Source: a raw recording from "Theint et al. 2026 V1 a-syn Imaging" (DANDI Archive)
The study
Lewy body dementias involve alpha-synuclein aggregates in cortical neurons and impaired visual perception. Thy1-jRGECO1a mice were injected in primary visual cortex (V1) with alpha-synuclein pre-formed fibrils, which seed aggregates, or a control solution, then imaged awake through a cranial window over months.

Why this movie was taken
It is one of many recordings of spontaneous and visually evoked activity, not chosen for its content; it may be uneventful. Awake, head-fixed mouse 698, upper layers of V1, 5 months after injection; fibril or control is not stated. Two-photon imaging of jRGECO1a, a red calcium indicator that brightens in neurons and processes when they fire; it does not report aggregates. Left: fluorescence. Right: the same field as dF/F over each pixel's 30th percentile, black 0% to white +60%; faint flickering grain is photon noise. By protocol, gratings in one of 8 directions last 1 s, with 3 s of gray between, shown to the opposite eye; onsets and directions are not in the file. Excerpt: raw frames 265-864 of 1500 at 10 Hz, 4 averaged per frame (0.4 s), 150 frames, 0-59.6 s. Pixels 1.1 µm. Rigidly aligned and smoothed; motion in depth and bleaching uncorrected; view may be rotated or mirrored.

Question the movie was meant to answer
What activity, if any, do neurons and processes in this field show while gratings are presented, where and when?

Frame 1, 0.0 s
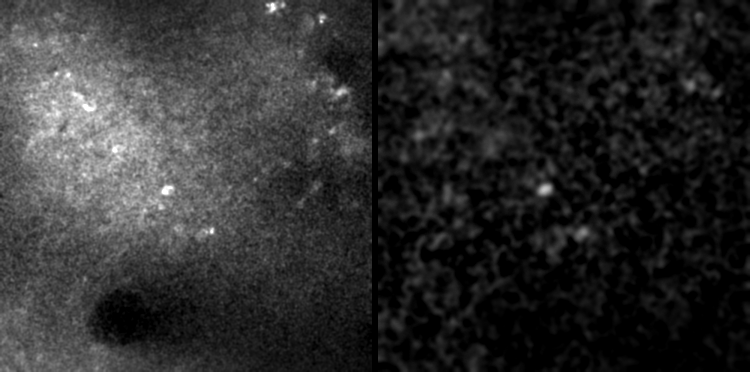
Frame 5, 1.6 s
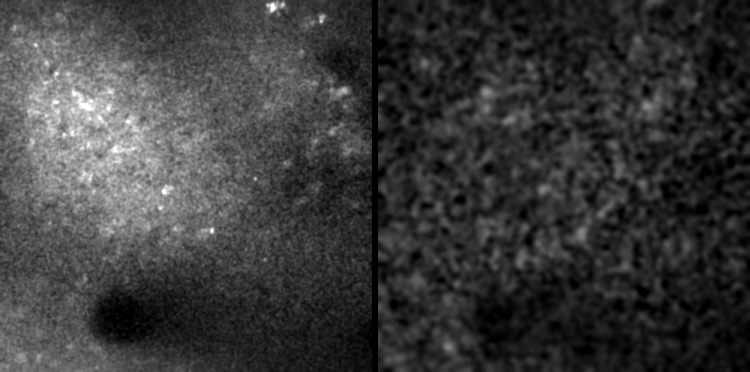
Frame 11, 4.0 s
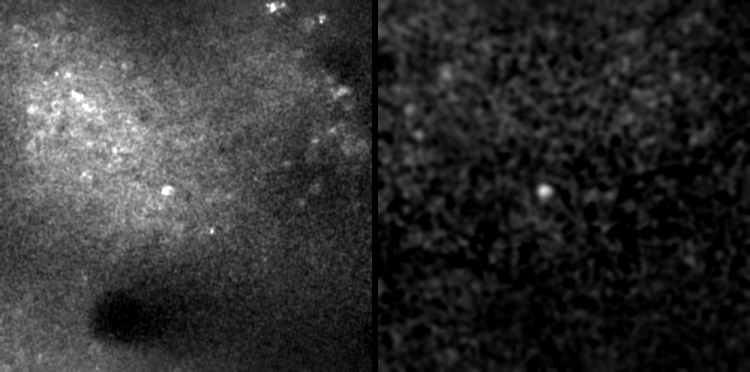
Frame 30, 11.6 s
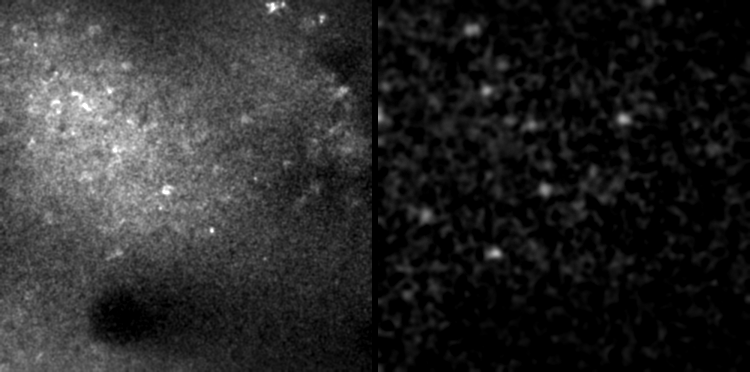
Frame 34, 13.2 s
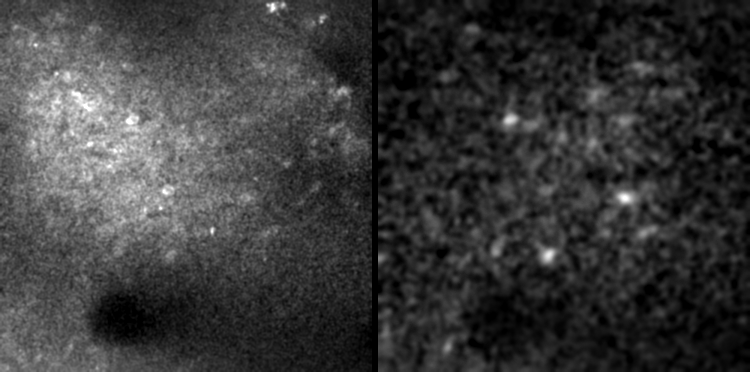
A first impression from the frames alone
A 4 s neuropil response occupies only part of a small V1 field. The vessel-side tissue rises at about 1.6-2.4 s of every 4 s cycle (clear at 22.0, 30.4, 45.6 and 54.0 s), while the richest upper neuropil hardly follows. The period matches the 1 s grating plus 3 s gray. It is unexpected that the tissue with most indicator signal responds least within a few hundred micrometres. A retinotopic edge, a difference in depth or layer across a tilted window, local suppression, or loss of responsive input are all possible; treatment is not stated, so no link to fibrils can be drawn.

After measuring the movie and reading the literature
Visual response fills only part of field
In this one recording of an awake mouse, the diffuse glow in the lower part of a 0.4 mm visual-cortex field brightened in all 15 of 15 four-second cycles, by about 4% and in step with the expected grating schedule, while the brightest upper part did not; the cause of the border is untested, though ordinary retinotopy or imaging depth would suffice.

The tests that would settle the cause cannot be run: there are no stimulus times, no black-screen recording of this field, no retinotopic map, no z-stack, no calcium-independent channel and no treatment label.

What is seen is solid, in one movie. The lower field's diffuse fluorescence rises for about 1.2 s of every 4 s and falls within one 0.4 s frame. It does so in 15 of 15 cycles (+4.3±0.5%); the upper rows average 0.0±0.4%, positive in 7 of 15. Window and regions chosen on some cycles hold on the rest, and the split vanishes at six other periods. The best period, 4.00-4.05 s, is the protocol's, so a grating response is a strong inference.

The first reader's framing needs correcting. Tissue of equal brightness responds below and not above, so position matters more than richness of indicator. Some facts go against a clean split: the dimmest upper tissue follows weakly (+1.3%), both side edges follow partly, and the border is a gradient a few tens of micrometres wide.

Artefacts do not explain the lower rise, but could shape the difference. A uniform light leak fails, since raw counts differ between regions, although a small one is possible. Movement is locked to the cycle; shifts are under 0.1 pixel and predict at most 1.0 of a 4.7% swing, yet regressing motion and fine contrast halves the component. Depth movement or vascular dimming (known for gratings, PMC12119086) could cancel an upper rise.

It does not repeat as such: 0 of 5 other movies has a responding beside a non-responding part. One of 3 other grating movies, mouse 969, has a twofold gradient with both parts responding. The same mouse's second field is nearly uniform, and mouse 284 shows no lock. Neither black-screen movie shows the split, but one has a weak whole-field 4 s component.

Retinotopy (about 40%) and depth or out-of-focus light (about 35%) lead. V1 neuropil is retinotopic (PMC8242089). The lower field has few sharp cells, but lower-left tissue with faint somata responds as strongly as the rest. I withdraw the vessel lumen as evidence, because 44% of its samples are clipped.

The nearest paper opened, PMC5519560, finds grating-evoked neuropil coherent over 200 µm. What remains is a single field with a border, untested in cause. The source paper was not readable, and no link to fibrils is warranted. Its use is as a caution for neuropil correction.

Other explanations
1. Additive monitor light leak (5% as main cause). A uniform leak would be equal in raw counts; lower-left is +3.09 and upper-left -0.44. A small leak is not excluded: subtracting 0.8 raw units still leaves lower +2.6%, but makes the upper -1.1%. The vessel lumen also rose (+0.82 raw), but 44% of its samples are clipped to black, so it supports neither leak nor haze.
2. Stimulus-locked movement (10% main cause, more as a contributor). For: x and y shifts lock to 4 s (p<=0.02, power 9-16 times), and upper fine contrast dips about 2.6% during the rise (p 0.06). Against: shifts under 0.1 px; coupling learned outside the cycle predicts 0.4-1.0% of a 4.7% swing. In rec_16236180 and rec_16236301 the same model with fine-contrast gain predicts 1.8-4.3% of 6-10% swings, so the test is not clean: gain rises with true signal too. Depth movement cancelling an upper rise is not excluded.
3. Hemodynamic occlusion (5-10%, or as a contributor that cancels an upper rise). Gratings lower GFP signal in two-photon V1 imaging, variably by depth and area (PMC12119086). Against it making the lower rise: sign is wrong. No vessel-width test was run.
4. Slow-scan row artefact (3%). For: gradient within 4-6 degrees of the row axis, and also along rows in rec_16236301. Against: one scan is 0.1 s of a 4 s cycle, and the border rises to the right.
5. Brightness dilution (5%). For: correlation -0.48. Against: equal-brightness patches differ.
6. Local suppression or lost input, including from fibrils (5-10%): not testable here.

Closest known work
Nearest: PMC5519560 (opened, passages read). Awake mouse V1 neuropil responds strongly to gratings and is coherent to at least 200 µm, noise correlation falling about 11% at 200 µm. Same: grating-evoked neuropil. Differs: it describes near-uniform patches; left over here is one field in one mouse where a responding and a non-responding part meet.
PMC8242089 (opened, passages): raw two-photon pixels including neuropil show clear retinotopy in mouse V1, so a border could be retinotopic. Differs: sparse-noise mapping, larger areas.
PMC12119086 (opened, passages): gratings lower activity-independent GFP signal, varying by depth and area.
PMC7092962 (opened, passages): grating responsiveness of V1 cells rises with depth. This runs against a simple 'shallower responds better' reading, though it concerns cells, not neuropil.
PMC6181368 (opened, passages): Thy1-jRGECO1a visual responses, fast decay, smooth widefield retinotopy.
PMC8643497 (opened, passages): cortical alpha-synuclein imaging; no neuropil visual map in the passages seen.

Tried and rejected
Uniform light leak: rejected as main cause. Lateral movement: locked but too small. Row-scan artefact: row profiles only slightly more variable than column profiles (1.47 against 1.13). Circular choice of window and region: held-out test passed. Chance split at any period: |t| of 1.3 or less at six other periods. Vessel lumen as a marker of out-of-focus light: dropped, 44% of samples clipped. Registration to the second 698 field: inconclusive, a 180-degree rotated control scored higher (0.77 against 0.69). Bright spots or cells: 8/108 upper and 2/18 lower exceed |t|>3 with no clear net effect; no claim made.
Raw-data handling: the 4-frame average gives 10 bins per 4 s cycle and cannot create a 4 s rhythm, but smears timing below 0.4 s. The 60 s excerpt (15 cycles of 150 s) gives few repeats of each direction. Rigid alignment does not correct depth, which could shape the regional difference. An error in the dark offset would rescale percentages in dim tissue, but not create a response in one half only.

